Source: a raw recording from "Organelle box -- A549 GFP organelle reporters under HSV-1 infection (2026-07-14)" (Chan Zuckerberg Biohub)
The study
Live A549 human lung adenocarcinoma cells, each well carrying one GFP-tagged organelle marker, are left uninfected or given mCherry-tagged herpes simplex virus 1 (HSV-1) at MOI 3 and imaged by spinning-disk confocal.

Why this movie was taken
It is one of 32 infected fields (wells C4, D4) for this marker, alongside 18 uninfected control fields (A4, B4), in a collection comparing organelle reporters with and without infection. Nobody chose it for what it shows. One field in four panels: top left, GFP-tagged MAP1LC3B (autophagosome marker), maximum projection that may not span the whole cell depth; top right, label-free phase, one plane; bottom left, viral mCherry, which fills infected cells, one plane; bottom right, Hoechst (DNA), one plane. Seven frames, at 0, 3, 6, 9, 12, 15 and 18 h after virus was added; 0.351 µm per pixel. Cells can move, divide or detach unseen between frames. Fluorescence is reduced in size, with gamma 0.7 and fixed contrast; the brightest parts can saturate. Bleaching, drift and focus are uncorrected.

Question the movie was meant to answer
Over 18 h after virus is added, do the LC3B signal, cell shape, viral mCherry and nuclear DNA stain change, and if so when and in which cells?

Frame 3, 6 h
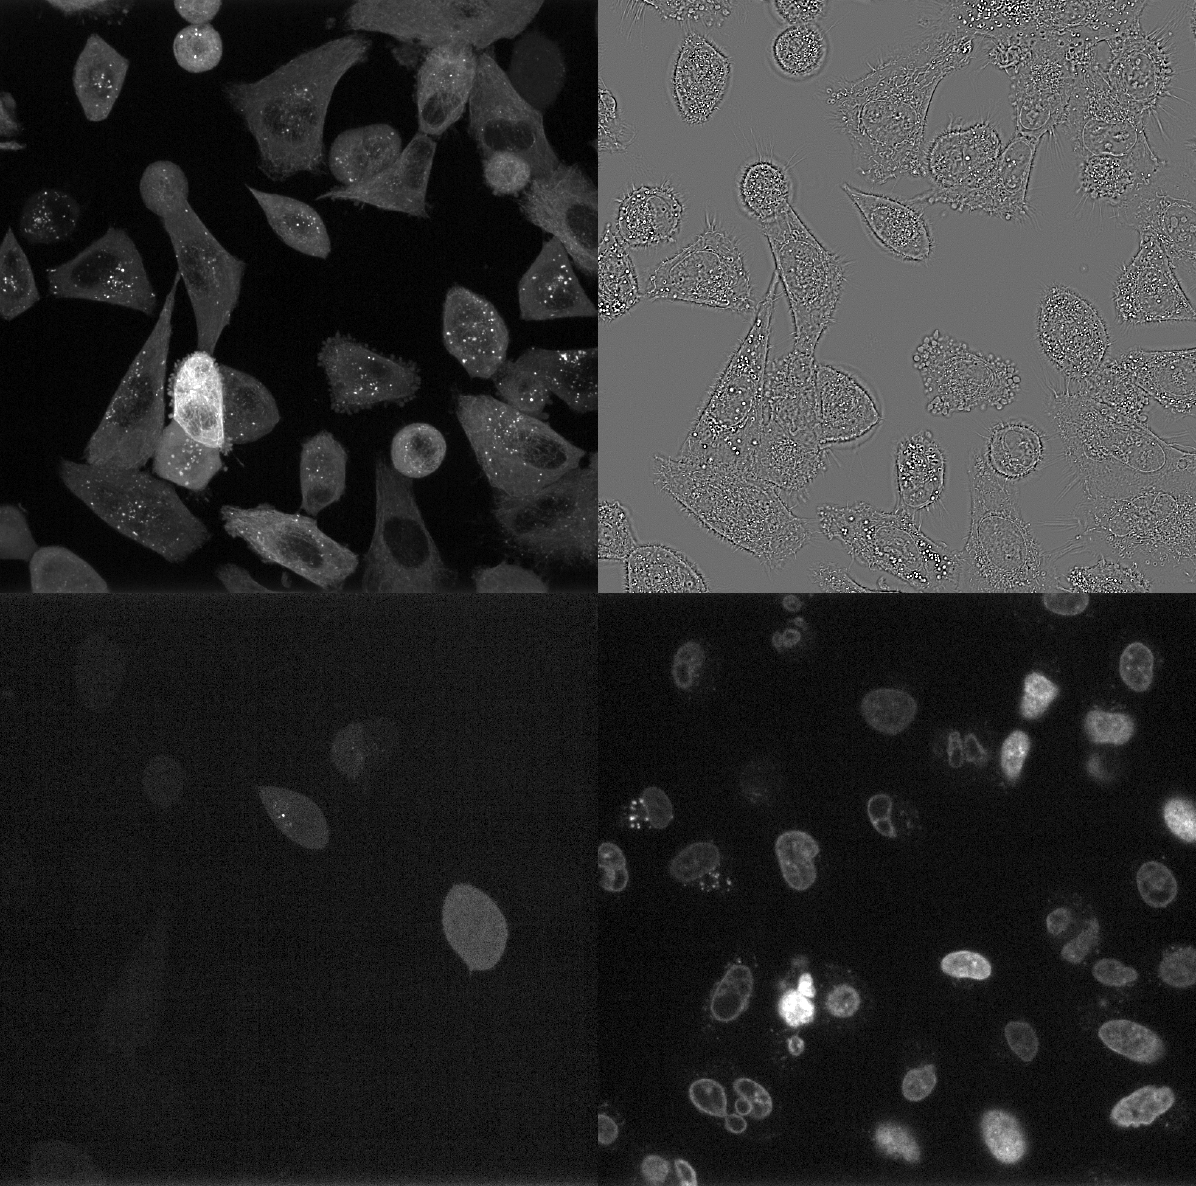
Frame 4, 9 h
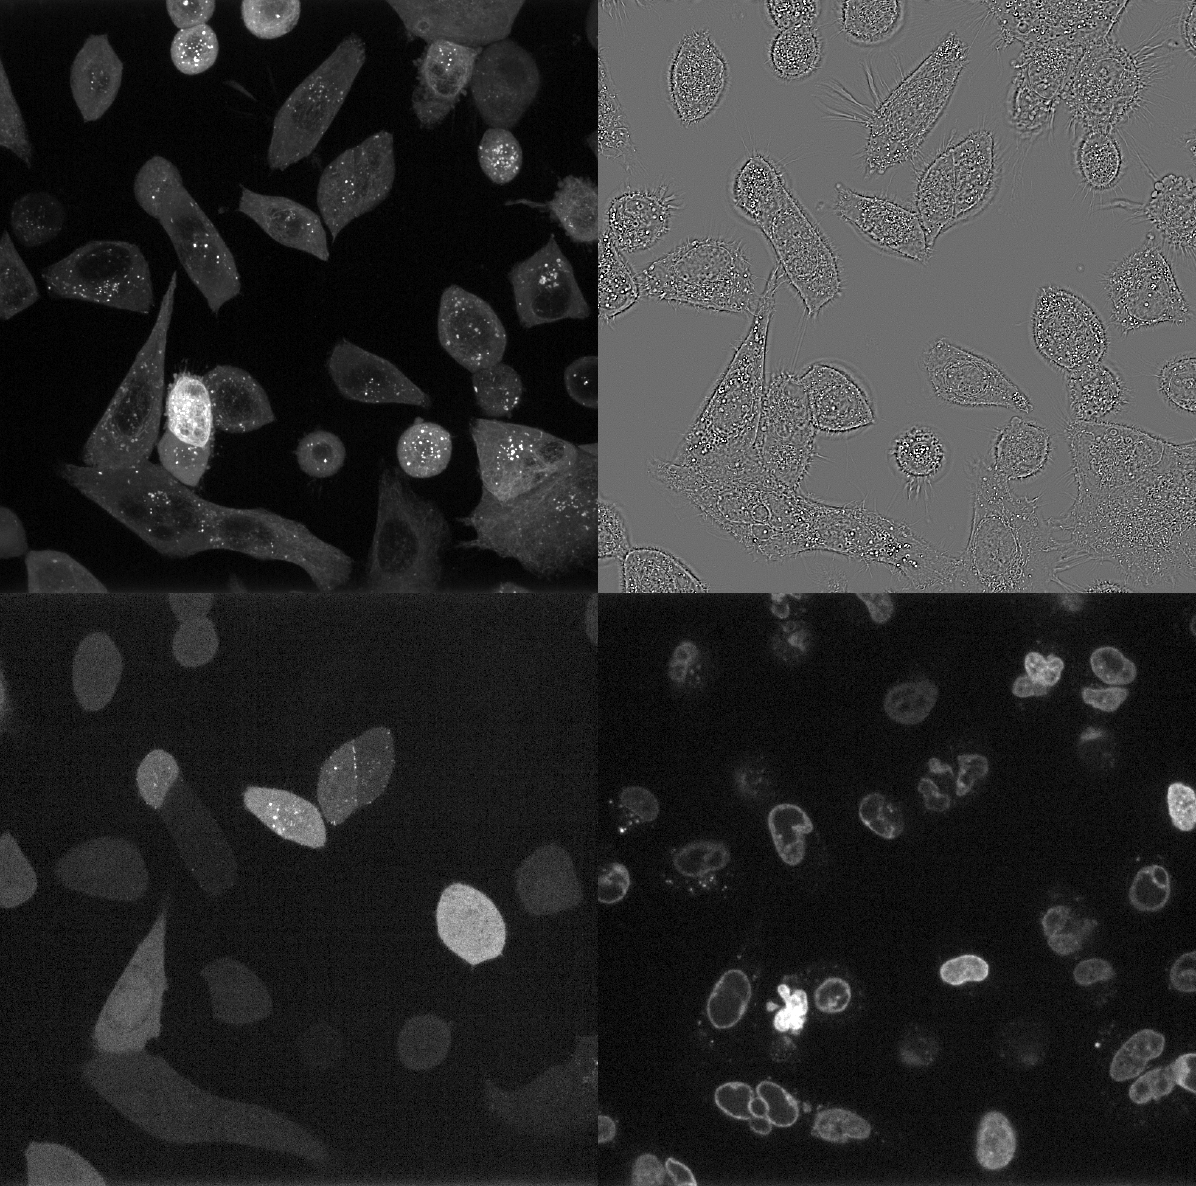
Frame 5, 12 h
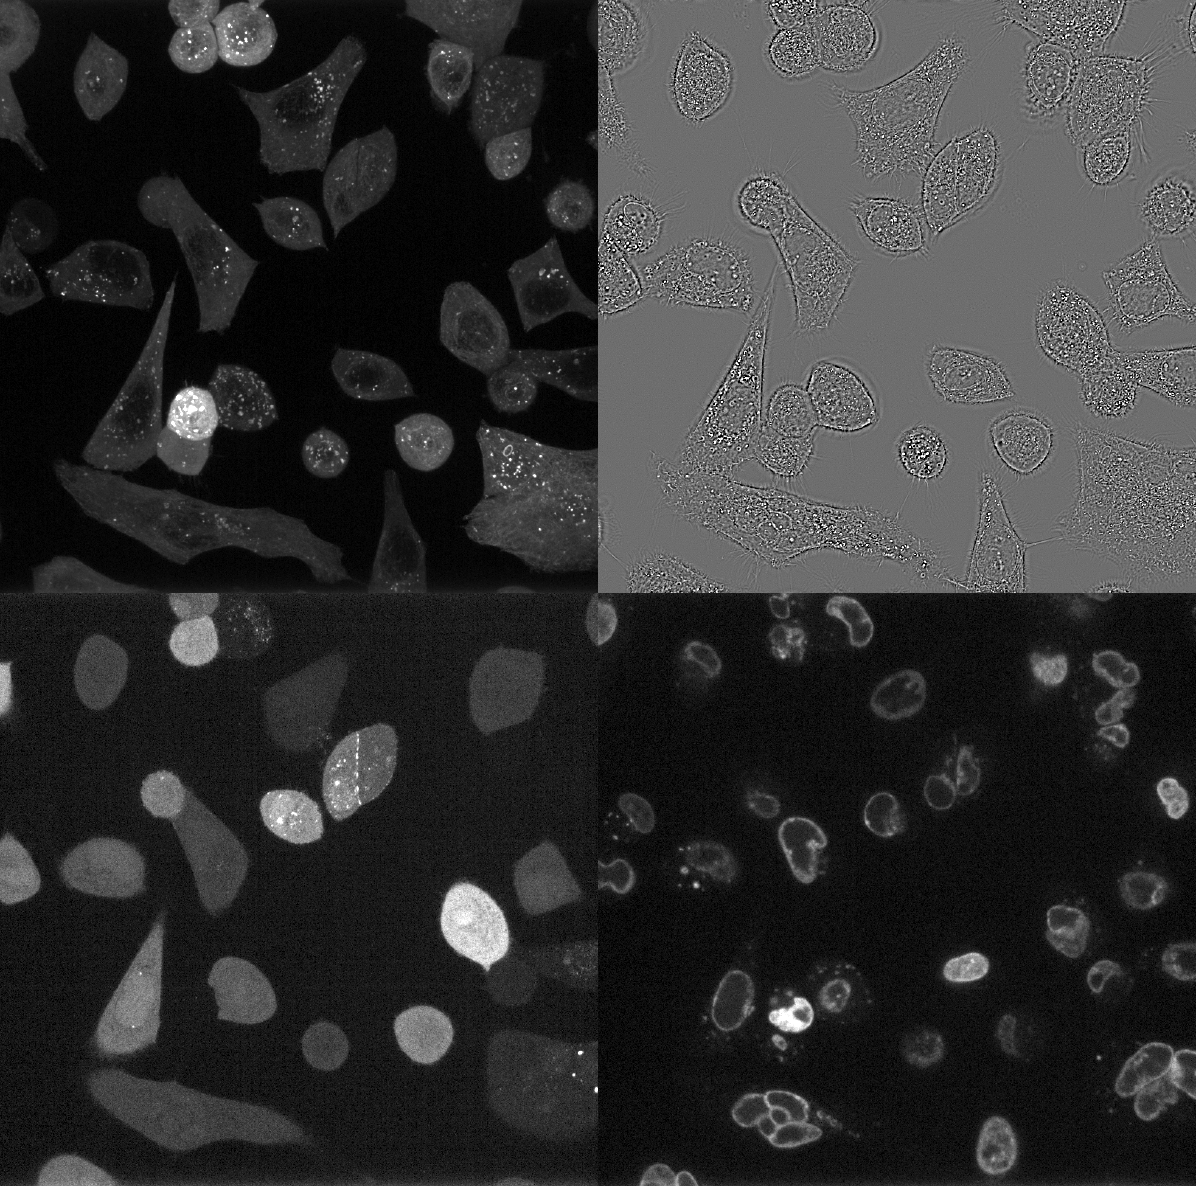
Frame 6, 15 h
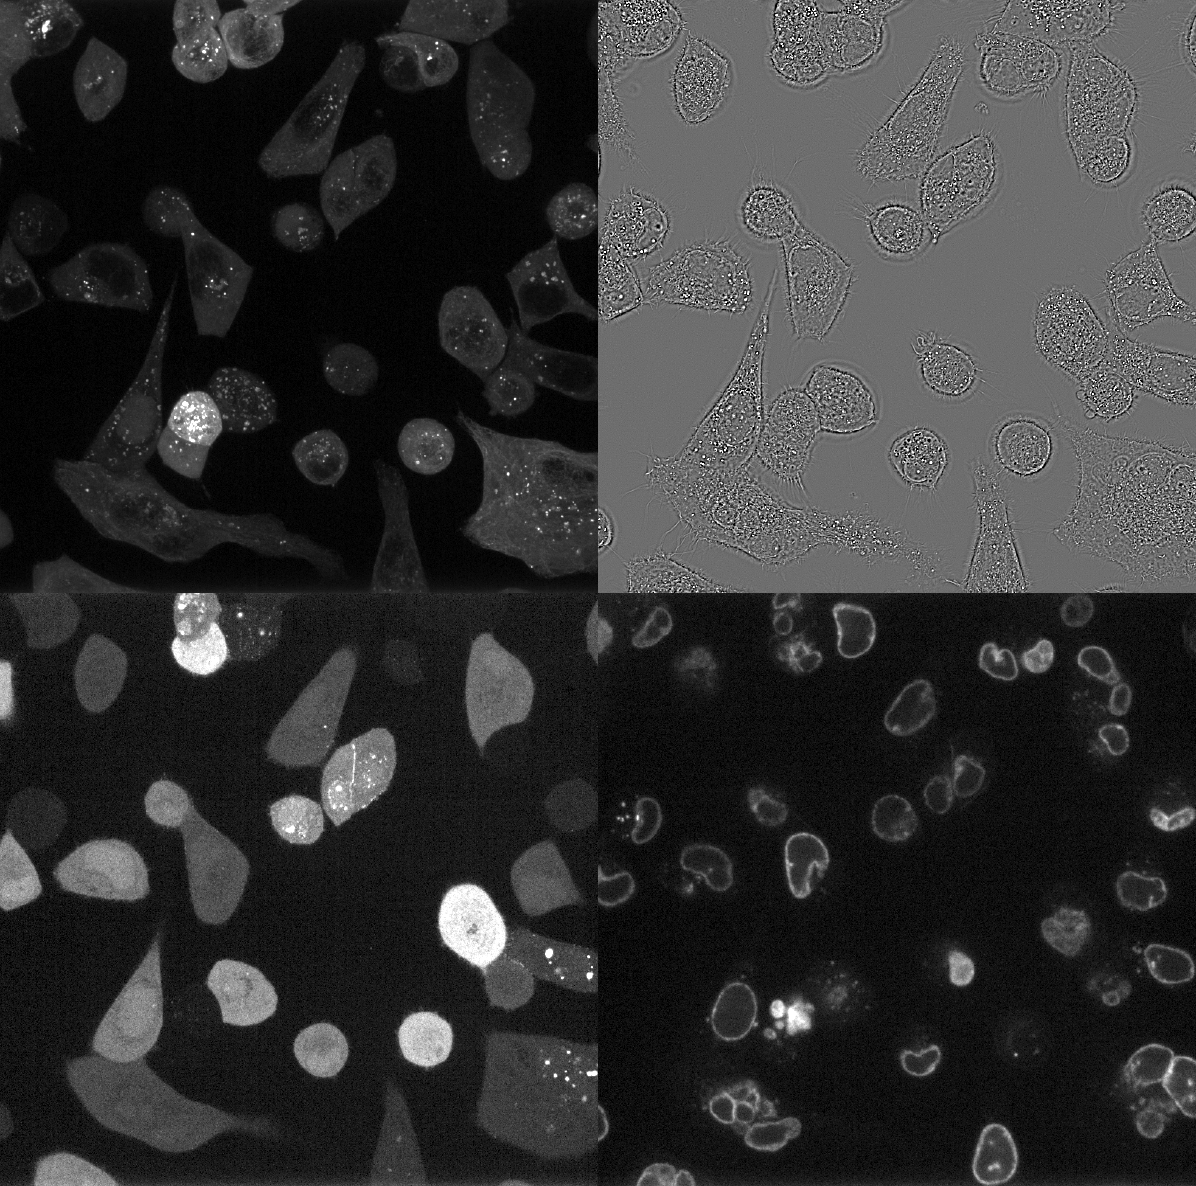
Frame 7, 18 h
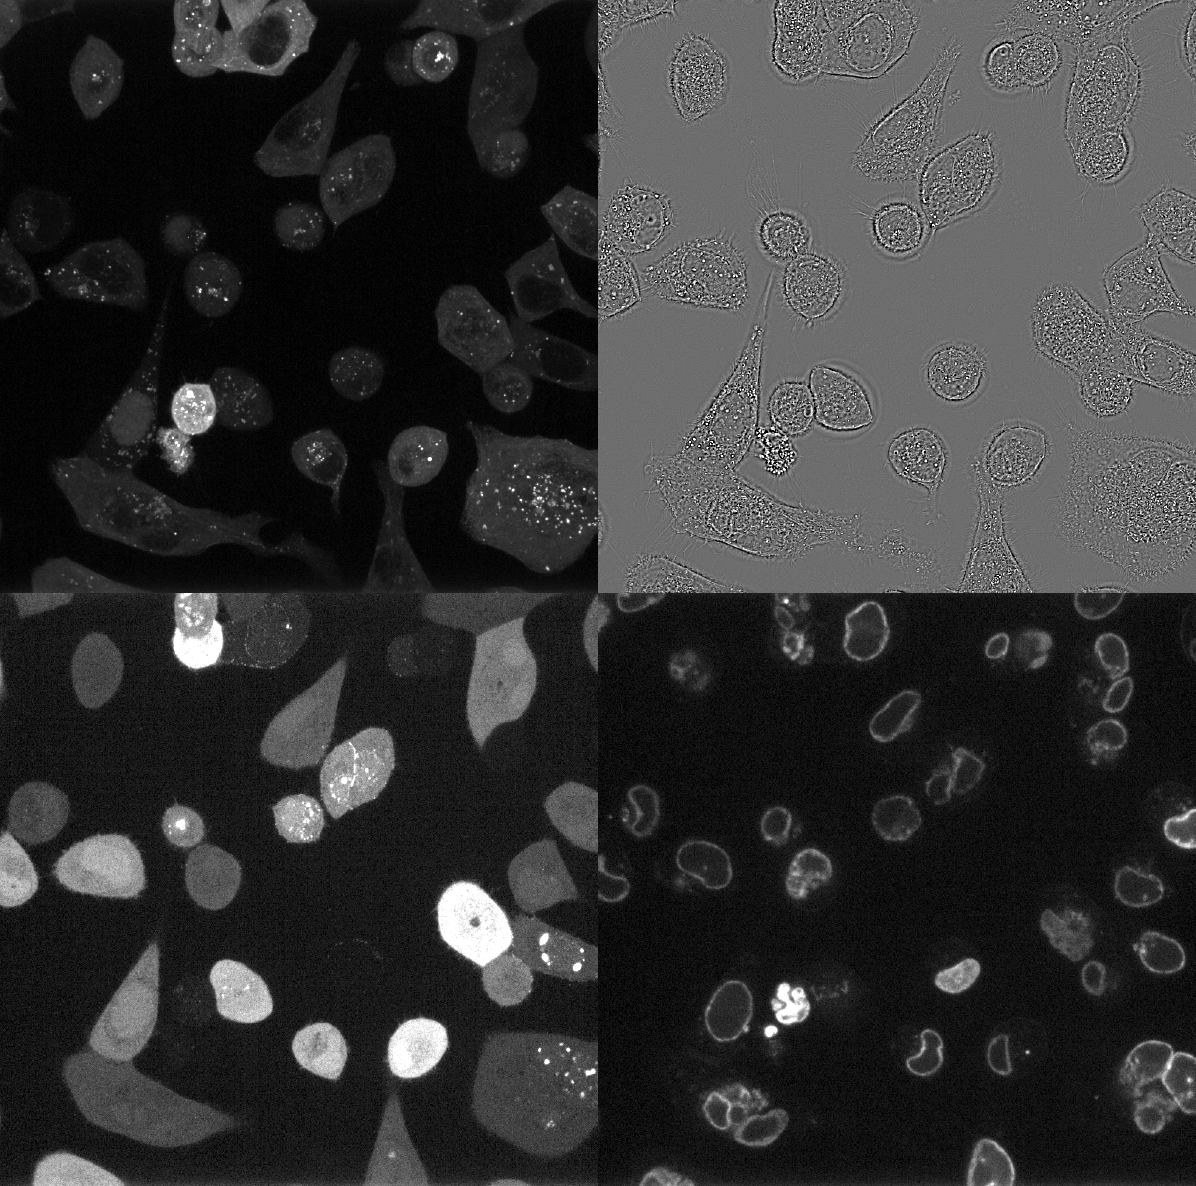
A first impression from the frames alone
A probable virus-driven cell fusion joins a non-expressing cell to an expressing one, followed by clustering LC3B puncta. Seen: at 9 h a sharp border separates an LC3B-rich, mCherry-negative cell from an LC3B-poorer, mCherry-positive one. By 12 h mCherry and diffuse LC3B are even across both and their nuclei touch. By 18 h this cell holds the field's most conspicuous group of bright LC3B puncta, along with mCherry foci. Known: HSV-1 glycoproteins can fuse cells, and syncytia gather their nuclei. Inference: the two opposite signals act as a natural cytoplasm-mixing assay, so fusion is better supported than two cells simply overlapping. Later puncta could mean autophagosome formation, blocked clearance, or delivery of unfused vesicles into a shared cytoplasm. The event matters because it delivers viral products to a cell that had not yet expressed them.

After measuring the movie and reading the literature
Herpes-infected lung cells seem to fuse, mixing contents
In a herpes-infected culture, a cell with no visible viral protein and an infected neighbour became one evenly filled cell between 9 and 12 hours, which is best explained by fusion, but only one of three such fused cells gained autophagy dots.

What cannot be tested here comes first: there is no membrane dye, z-stack or fusion-defective virus, and frames are 3 h apart. Membrane opening and viral cause are inferred.

At 9 h, an upper cell rich in LC3B and without detectable mCherry meets a lower, mCherry-positive cell at a sharp border. GFP reads 214 against 134 and mCherry 4 against 36. At 12 h the values are 145 against 141 and 51 against 56, and at 18 h they match. A small mCherry deficit and a faint GFP border persist at 12 h. GFP is a maximum projection and could blend stacked cells, but mCherry is one plane and is also nearly flat. Fusion is the best reading, about 85%.

Three candidate events were found in four infected movies: this one, one at the main movie's lower left, and one in another well, field_D_4_8, where mCherry of 84 and 28 became 131 and 131 while a touching cell stayed at 313. Among 15 hand-picked touching pairs with a measured mCherry step, 2 levelled and 13 did not, so touching alone is not enough. One unfused pair drifted slowly together over 9 h, which shows that convergence by itself is not proof. Neither of two controls showed mixing by eye.

The LC3B link is weak. Only 1 of 3 fused cells gained puncta. In that cell the count had already doubled, 28 to 61, before mixing and was 60 after it; yet bright puncta did rise, 20 to 34 at the strictest threshold, and reached 52 at 18 h, and its relative density rose while the field's fell. The other two fused cells lost puncta, partly through general dimming, and an unfused cell held 115.

A smaller point survives. Puncta remained 2-7 times denser on the donor side at 12 h, after soluble LC3B had nearly evened out, then shifted toward the nuclei by 18 h at every threshold tried. This is one cell; new formation and cell movement are not excluded.

The movie does not show delivery of virus to an uninfected cell, since at MOI 3 the partner may already have been infected.

The record has no paper and reports none of this. HSV-1 fusion is known and described as rare (PMC5962101; strain here not stated); fusion raising LC3 vesicles is reported for measles (PMC3784470). This is a clear live case of a known event.

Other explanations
1) Independent late mCherry expression, no fusion (about 8%). For: 3 h gaps; main centre-right pair drifted from 172 vs 88 to 406 vs 365 over 9 h with its border line still present. Against: LR levelled in one interval in both channels and stayed level.
2) Overlapping or stacked cells (about 7%). For: GFP is a projection; a faint border remains at 12 h. Against: mCherry is one plane and is nearly flat across the area.
3) Fusion not caused by virus, or sister cells reopening (about 8%). For: at 0 h two nuclei lie side by side at this site in what looks like one area, and lineage from 3 to 6 h is uncertain; binucleate cells exist in controls. Against: clear LC3B and mCherry steps separate the partners at 9 h; no mixing seen in 2 of 2 controls by eye.
4) Fusion raises LC3B puncta (about 15-20%, a separate question). For: LR bright puncta rose 34 to 46 (above 90) and 20 to 34 (above 130) across the fusion step and reached 62 and 52 at 18 h; relative density rose while the field fell; measles precedent. Against: the threshold-60 count doubled before mixing and was flat across it (61 to 60); lower-left fell from 59 (24+35) to 23, 11, 12, 19 and the D_4_8 pair went 35 to 18 to 25, though field dimming contributes; an unfused giant binucleate cell in field_C_4_5 held 115.

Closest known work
Nearest for fusion: PMC5962101 (opened at passages). Same: HSV-1-infected cells fusing. Differs: Vero and BHK cells, mainly salubrinal-induced, fixed or flow readouts; it says fusion rarely occurs in HSV-1 infections.
Nearest for LC3: PMC3784470 (opened at passages). Same: fusion and GFP-LC3 vesicles; measles infection, H/F-driven and PEG-forced fusion raise autophagosomes. Differs: another virus, population counts normalised per nucleus; here only 1 of 3 fused cells gained puncta, not normalised per nucleus.
PMC13556964 (opened at passages): review of syncytium-forming HSV-1, no such live sequence in the passages read.
Abstracts only: PMC4431828 (VZV protein transfer into axons); PMC12294389 (LC3B staining in HSV-1 infection).
Left as new: the live two-colour example and the later movement of puncta than of soluble LC3B, in one cell. I found no report of that lag, but did not search for it specifically.

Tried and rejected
Pair survey: of 11 further pairs, the 8 counted as non-fusing are main P1, P2, P4; field_D_4_4 Q1-Q4; field_C_4_5 R3. Samples for R1 and R2 missed a cell, and main P3 does not clearly touch, so these 3 were dropped. Q4 frame 5 and Q1 frame 5 had one misplaced sample; Q2's step shrank to 1.55-fold. The other 5 non-fusing pairs are main C and D, field_D_4_8 A and B and its left neighbour.
Whole-field puncta density by mCherry status gave no fusion effect. Puncta distance to nuclei barely informative. Centre-right main pair rejected as fusion because its mCherry line persists. field_D_4_4 cell with one mottled and one rim-stained nucleus: partners untraceable.
Artefacts: median GFP in the main field falls from 103 to 63 over the movie, which biases fixed-threshold counts down late. The bottom-edge mCherry strip is instrumental and was excluded. Display scaling cannot create the levelling, since both sides share one scale; saturation is not involved at these levels.

